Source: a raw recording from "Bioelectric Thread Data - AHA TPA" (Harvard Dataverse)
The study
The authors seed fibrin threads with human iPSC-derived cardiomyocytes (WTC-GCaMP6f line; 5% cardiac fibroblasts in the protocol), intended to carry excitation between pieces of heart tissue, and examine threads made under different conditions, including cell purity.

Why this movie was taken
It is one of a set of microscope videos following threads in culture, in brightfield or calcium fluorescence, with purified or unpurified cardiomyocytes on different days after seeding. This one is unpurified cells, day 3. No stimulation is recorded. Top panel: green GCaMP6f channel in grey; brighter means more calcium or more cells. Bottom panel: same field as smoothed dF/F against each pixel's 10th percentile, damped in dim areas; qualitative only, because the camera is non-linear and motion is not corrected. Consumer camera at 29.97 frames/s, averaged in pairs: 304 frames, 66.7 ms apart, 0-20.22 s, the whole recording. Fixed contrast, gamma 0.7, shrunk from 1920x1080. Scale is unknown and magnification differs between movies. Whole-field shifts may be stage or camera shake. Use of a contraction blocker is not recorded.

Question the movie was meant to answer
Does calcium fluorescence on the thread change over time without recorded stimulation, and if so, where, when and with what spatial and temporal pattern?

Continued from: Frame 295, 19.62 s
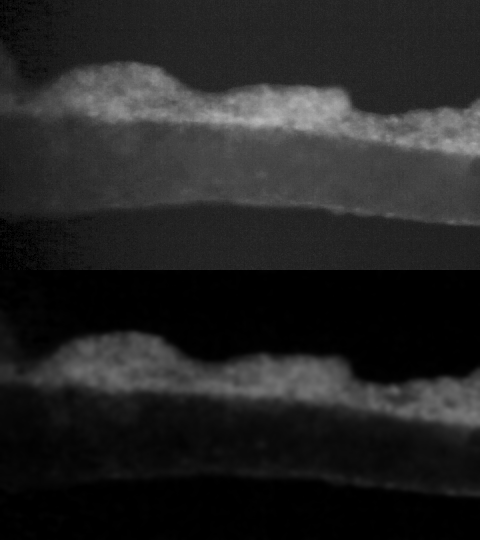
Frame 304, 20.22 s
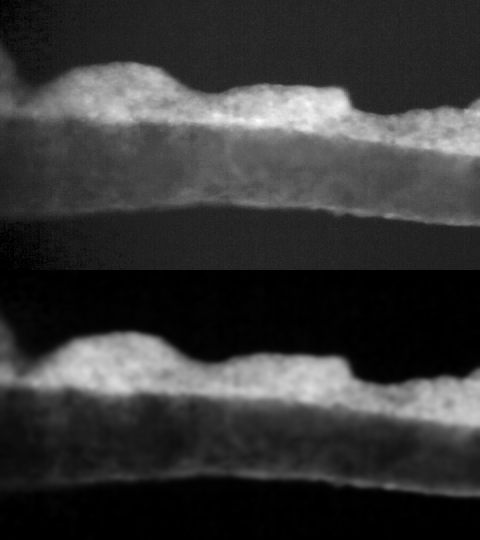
The cardiomyocytes complete the upstroke of their fifth beat and begin recovery as the recording ends. dF/F climbs together in all the mounds, the bridges and the opposite rim, peaks around 19.95 s, roughly 0.45 s after onset, and is clearly falling by 20.22 s. Calcium removal now exceeds entry and release, but the end of this transient goes unseen.

The near mound, last of the three to start, catches up by the peak, where it and the middle mound both clip the display. Its late start therefore reflects when excitation arrived, not a weaker response. The patches towards the far mound, dark at 19.62 s, largely fill in by 20.22 s, so some cells there probably rise late as well as weakly.

Overall, the unstimulated strip fires five similar, nearly synchronous beats about 4.5 s apart. Excitation led from the far side in beats one, two and five and from the near-to-middle stretch in beats three and four. This fits slow, competing pacemaker sites joined by gap junctions, but whether the pacemaking cells lie inside the field, and whether the tissue contracts, remain unresolved.

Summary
Human iPSC-derived cardiomyocytes, in mounds joined by low bridges along a fibrin thread, behave as one slowly self-firing tissue. They rest until about 1.5 s, then beat five times, with upstrokes beginning near 1.6, 6.2, 10.7, 15.15 and 19.5 s. The intervals are about 4.6, 4.5, 4.5 and 4.35 s, or 13-14 beats per minute.

In each beat, GCaMP6f reports calcium rising nearly together in all mounds, bridges and the thread's opposite rim, peaking about 0.45 s after the first faint signal. As in cardiomyocytes generally, L-type entry and sarcoplasmic reticulum release probably drive this rise; GCaMP6f's own half-rise, about 10 ms at 37 °C in vitro (PMC5138832), adds little. Calcium then falls steeply, probably through SERCA and sodium-calcium exchange, and returns to baseline about 2-2.5 s after onset in the four complete beats.

Excitation crosses the strip within about 45 ms, suggesting gap-junction coupling. Beats one, two and five lead from the far side; beats three and four lead from the near-to-middle stretch. Contraction remains unresolved. The fifth beat is still declining when the recording ends at 20.22 s.

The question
The movie largely answers the question. It clearly shows calcium changing without recorded stimulation: dF/F is at or near baseline at 0.00, 5.41, 10.01, 14.48 and 18.95 s, and high at 1.74, 6.34, 10.81, 15.28 and 19.62 s. The cells in all the mounds, bridges and opposite rim take part, while the thread's face changes weakly, perhaps from sparse cells or scattered light. The pattern is five regular, nearly synchronous transients about 4.5 s apart, with no extra beats or visible local releases.

Direction shows once rise times are interpolated between frames: the near mound lags the far one by roughly 15-30 ms in beats one, two and five, and leads it by about 20 ms in beats three and four. Conduction velocity cannot be given because the scale is unknown, and the pacemaking cells may lie outside the field. One thread without controls cannot show an effect of purity.

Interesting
1. The leading site moves between beats while the interval changes little. At least two groups of pacemaking cells may compete, each resetting the other through coupling; leading-site shifts are known in the sinoatrial node (PMC13134431). Confidence in the reversal is high, since a fixed camera delay or regional brightness cannot reverse between beats; its cause is a guess. A longer recording with fast voltage mapping of the whole thread would test it.

2. The near mound recovers before the middle mound, whose far shoulder recovers last in all four complete beats, whichever side led. Half-peak duration is about 0.72, 0.78 and 0.87 s in these three regions. This probably means local differences in action potential duration or clearance. Confidence is moderate, because the camera is non-linear and the middle mound clips at the peak. Combined voltage and ratiometric calcium imaging would separate these.

3. A patch between the middle and far mounds rises slowly and clears slowly in each complete beat, while one spot within the far mound stays about a fifth dimmer than its surroundings. They may hold immature or poorly coupled myocytes and non-myocytes, respectively. A small spot on the thread's face also clears about 0.1 s or more later than its surroundings in most beats, perhaps one sparse cell. The patterns are fairly certain, their causes are not. Staining for troponin T, vimentin and connexin-43, and confocal calcium imaging, would help.

